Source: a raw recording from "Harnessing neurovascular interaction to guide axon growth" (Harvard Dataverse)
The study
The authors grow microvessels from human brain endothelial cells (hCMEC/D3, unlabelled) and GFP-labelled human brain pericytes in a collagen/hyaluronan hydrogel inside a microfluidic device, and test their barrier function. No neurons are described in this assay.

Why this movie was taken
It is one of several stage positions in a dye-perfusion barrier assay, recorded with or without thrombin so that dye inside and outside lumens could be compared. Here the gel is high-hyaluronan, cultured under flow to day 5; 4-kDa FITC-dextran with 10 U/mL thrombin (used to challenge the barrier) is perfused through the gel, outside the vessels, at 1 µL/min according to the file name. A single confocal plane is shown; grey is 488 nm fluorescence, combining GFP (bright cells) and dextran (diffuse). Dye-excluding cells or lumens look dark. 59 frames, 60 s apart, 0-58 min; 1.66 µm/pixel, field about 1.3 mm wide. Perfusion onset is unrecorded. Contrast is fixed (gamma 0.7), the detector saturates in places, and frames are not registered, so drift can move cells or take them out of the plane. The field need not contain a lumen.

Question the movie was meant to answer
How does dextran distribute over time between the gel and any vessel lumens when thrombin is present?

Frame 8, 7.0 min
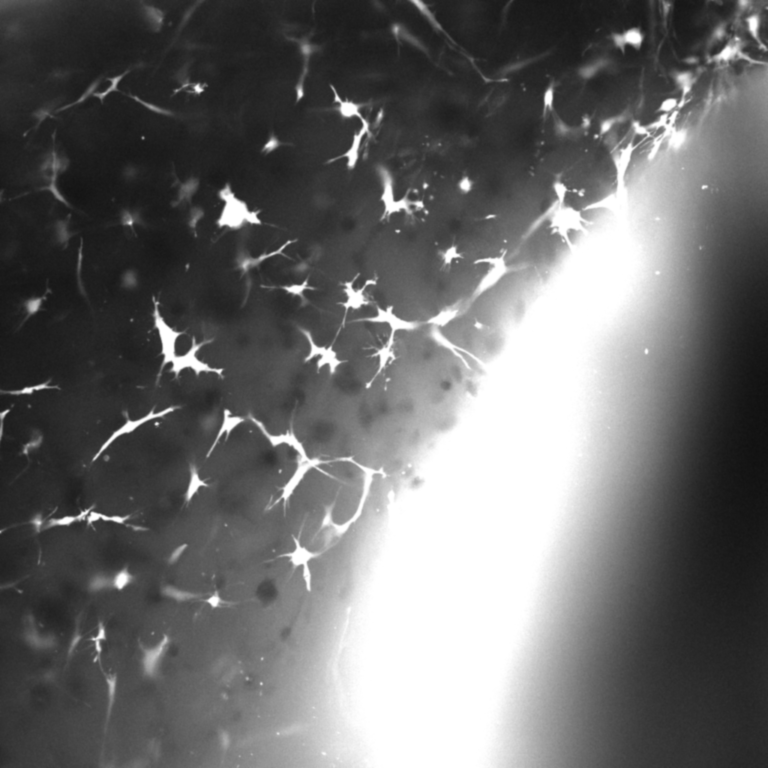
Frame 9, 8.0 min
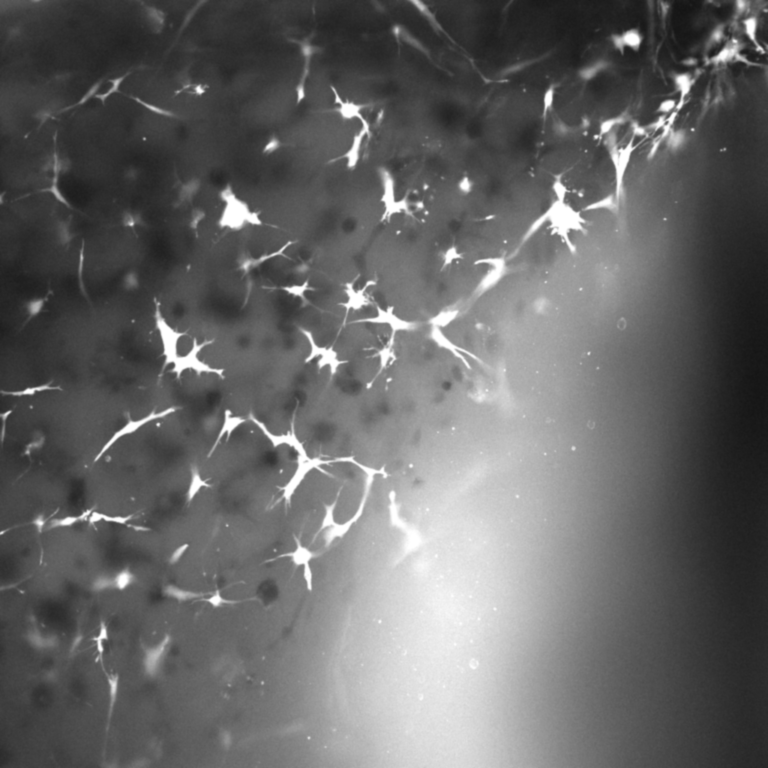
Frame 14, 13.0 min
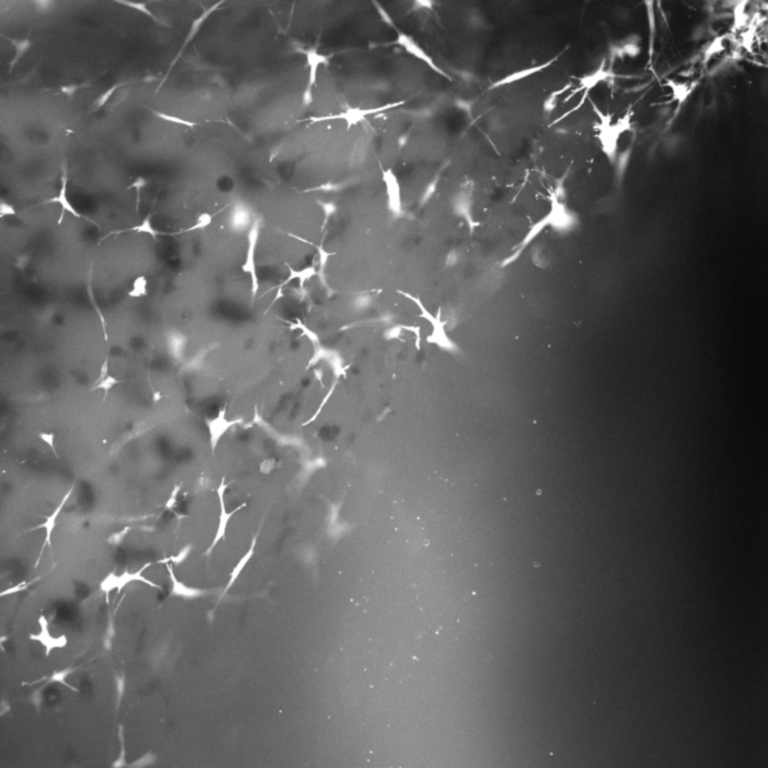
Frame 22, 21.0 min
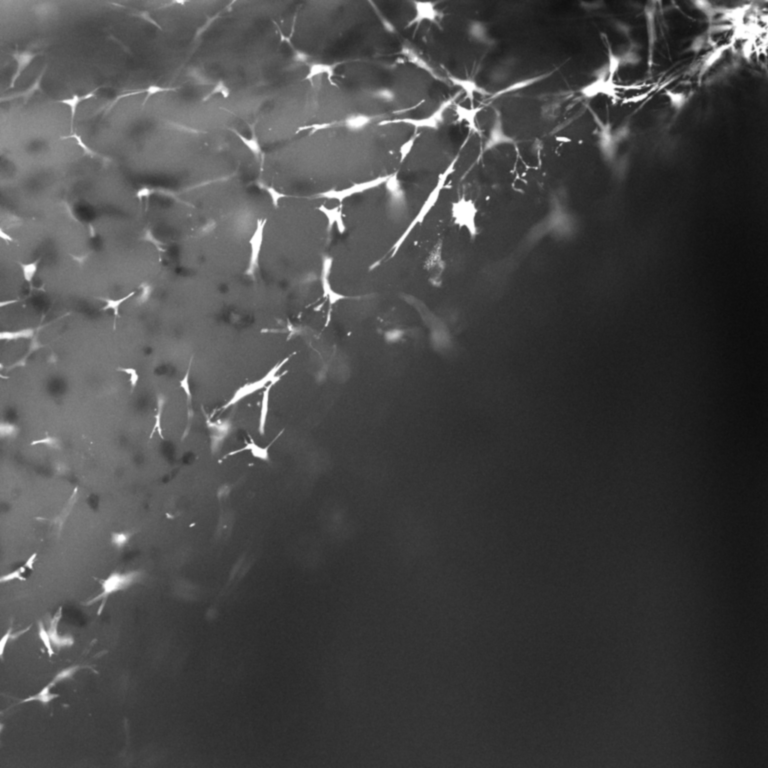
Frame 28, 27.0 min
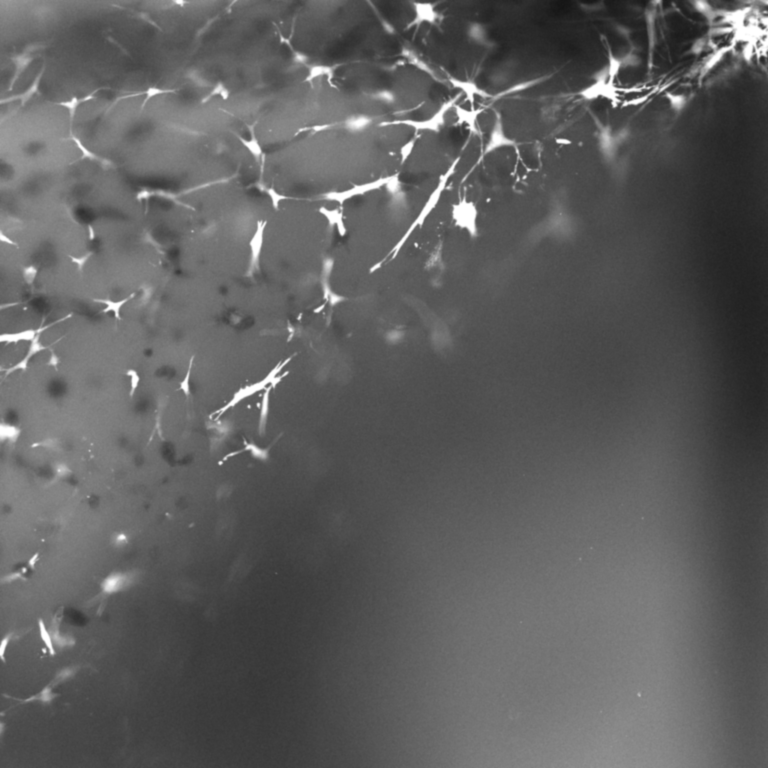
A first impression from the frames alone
The gel converges and recoils in the plane while the optical section sweeps through it and comes back, as if both were one reversible deformation. Seen: from about 8 min deep pericytes and GFP-negative patches shift together toward the channel, stop by about 27 min and then move back until the end. Over the same period different pericytes come into focus, the view is most stable at about 23-36 min, and cells seen at 9-14 min reappear at 51-58 min. Inference: in-plane strain and axial displacement share a time course and turning point, so the gel may be bulging, tilting or compacting and then relaxing, with the focus change being partly real gel motion and not only stage drift. Cell traction after thrombin, perfusion pressure, and osmotic or poroelastic compaction could all do this. Established: thrombin can drive RhoA-dependent contraction in cells that carry PAR1. Stage or thermal drift through a sloped gel remains the main rival, although cells moving apart in the plane during recoil is hard to explain by drift alone.

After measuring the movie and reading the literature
A cell-filled gel shifts, then partly recoils
In all four opened views of one device perfused with dye and thrombin, the cell-filled gel slid for about 20 minutes and then moved partly back; in the two views that include the device wall, the wall stayed almost still and sharp, so the gel itself moved rather than only the microscope, but what drove it is unknown.

First, what could not be tested: there are no beads, z-stacks or pressure records, no thrombin-free control from this device, and no device wall in the main field. The cause is therefore unknown.

What is seen is clear. In the main field, cells are almost still for seven minutes, then from frame 8 the gel slides about 13 µm right and 22 µm down, turns near frame 26 and moves back. The reversal appears in 4 of 4 fields, all from one device.

Two tests separate gel motion from drift. In 2 of 2 fields that contain a jagged device wall, the wall moved at most 1-3 µm while the gel moved over 40 µm. In field 02 the wall also stayed sharp while the gel's cells were replaced by others: at frame 28, filtered correlation with frame 9 was 0.98 for wall and 0.14 for gel. Second, late frames were paired with early frames showing the same cells at similar focus. In 2 of 2 usable fields they did not superpose: main cells lay 15 µm to the left and were spread by 3.8% in x, and field 04 cells lay 20 µm to the left and were spread by about 1%. Field 04 also moved opposite in y to the other three. A wall extends in depth, so the claim about focus is weaker than the claim about the plane.

The first reader is right about shared timing and about drift being insufficient, but 'one reversible deformation' is too simple. x overshoots, y and focus return incompletely, and the paths differ. Apparent area fell 5-14% in three fields, but those outgoing values mix contraction with tilted cells swept through the plane. Recovery was near complete in two fields, about one third in field 04, and absent or unmeasurable in saturated field 01.

For the cause, evidence is divided. Thrombin contraction has a published precedent: collagen gels of uterine muscle cells contract 15-36% within 15-30 min, in one line falling by 35 min (PMC2645409). Against it, 0 of 1 other thrombin devices showed the cycle, and slow contraction preceded the bright bolus in 2 of 4 fields. Two no-thrombin movies barely moved, but differ in date, gel and cell number. Perfusion loading fits the velocity step at frame 8 and the shared sideways motion; against it, a second bolus at frame 50 changed nothing.

The source passages read do not mention gel motion; limited searches found no report of it in such an assay. The practical point is modest: in this device, a fixed plane did not follow fixed cells.

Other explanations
1) Stage or thermal drift as main cause, about 0.05. Predicts wall and cells move together, all fields shift alike, superposition at equal focus. Failed in 2 of 2 wall fields, in 1 of 4 fields moving the opposite way in y, and in 2 of 2 usable matched-focus fields. A small added drift remains possible (wall moves 1-3 µm).
2) Focal sweep past tilted cells as the whole effect, about 0.03; as a part of the outgoing strain, likely. Against as whole: 15-20 µm displacement at matched focus.
3) Perfusion or poroelastic loading, about 0.40. FOR: main dx steps from about -0.5 to +2.7 µm/min around the frame-8 bolus; shared +x motion; channel dye bottoms at about frame 17, recovers by about 36, so delivery was uneven. AGAINST: a second bolus at frame 50 left the velocity about -1.0 µm/min. Dye is not pressure.
4) Thrombin-driven contraction, 0.25-0.30. FOR: convergence, minutes time scale, not seen in 2 no-thrombin movies. AGAINST: 0 of 1 other thrombin devices shows it; slow contraction precedes the bolus in 2 of 4 fields; no inhibitor or matched control.
5) Osmotic, temperature or other medium effects, about 0.30: untested.

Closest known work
Nearest opened: PMC2645409. Thrombin 1 U/mL contracts collagen gels holding uterine smooth muscle cells: primary cells 15.5% at 30 min; an immortal line 36.3% at 15 min falling to 17.1% at 35 min; blocked by hirudin. Same: collagen gel, thrombin, minutes, effect falling in one line. Differs: released gels, no flow, no hyaluronan, muscle cells, with controls. What is left as new: fiducial-checked gel motion with hysteresis inside a perfused vessel-gel barrier assay, in one device, cause unknown.
PMC9232152 (opened): background statement that thrombin causes acute transient endothelial changes and raises traction; 2D.
PMC10539030 (opened): interstitial pressure in poroelastic hydrogel devices; passages found do not describe this motion.
PMC2764386, PMC5635002, PMC5714996: not opened, search openings only; collagen mechanics leads.

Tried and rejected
Cumulative affine strain alone was not accepted: field 01 is too saturated late (fewer than 12 patches after frame 23) and tilted cells bias it. The first wall correlation (0.998) was dominated by the dark/bright edge, so it was repeated with high-pass filtering and a blur control. Matched-focus values in fields 02 and 01 are contaminated by wall patches and saturation and are not used. The dark upper band of the main field moves from y 81 to 97 and back to 74 px, apparently with the gel, and the right channel edge changes with dye filling, so neither is a device fiducial. A gel response to the second bolus was looked for and not seen. Projection or averaging cannot explain the result: the movie is a single plane, unprojected, with no repeated frames. Resizing, smoothing and gamma are uniform and cannot move cells relative to a wall in the same frame. Saturation (up to about 58% of a field in displayed frames) does damage late measurements. Single-plane sampling is the real limit, because it mixes depth and lateral motion.

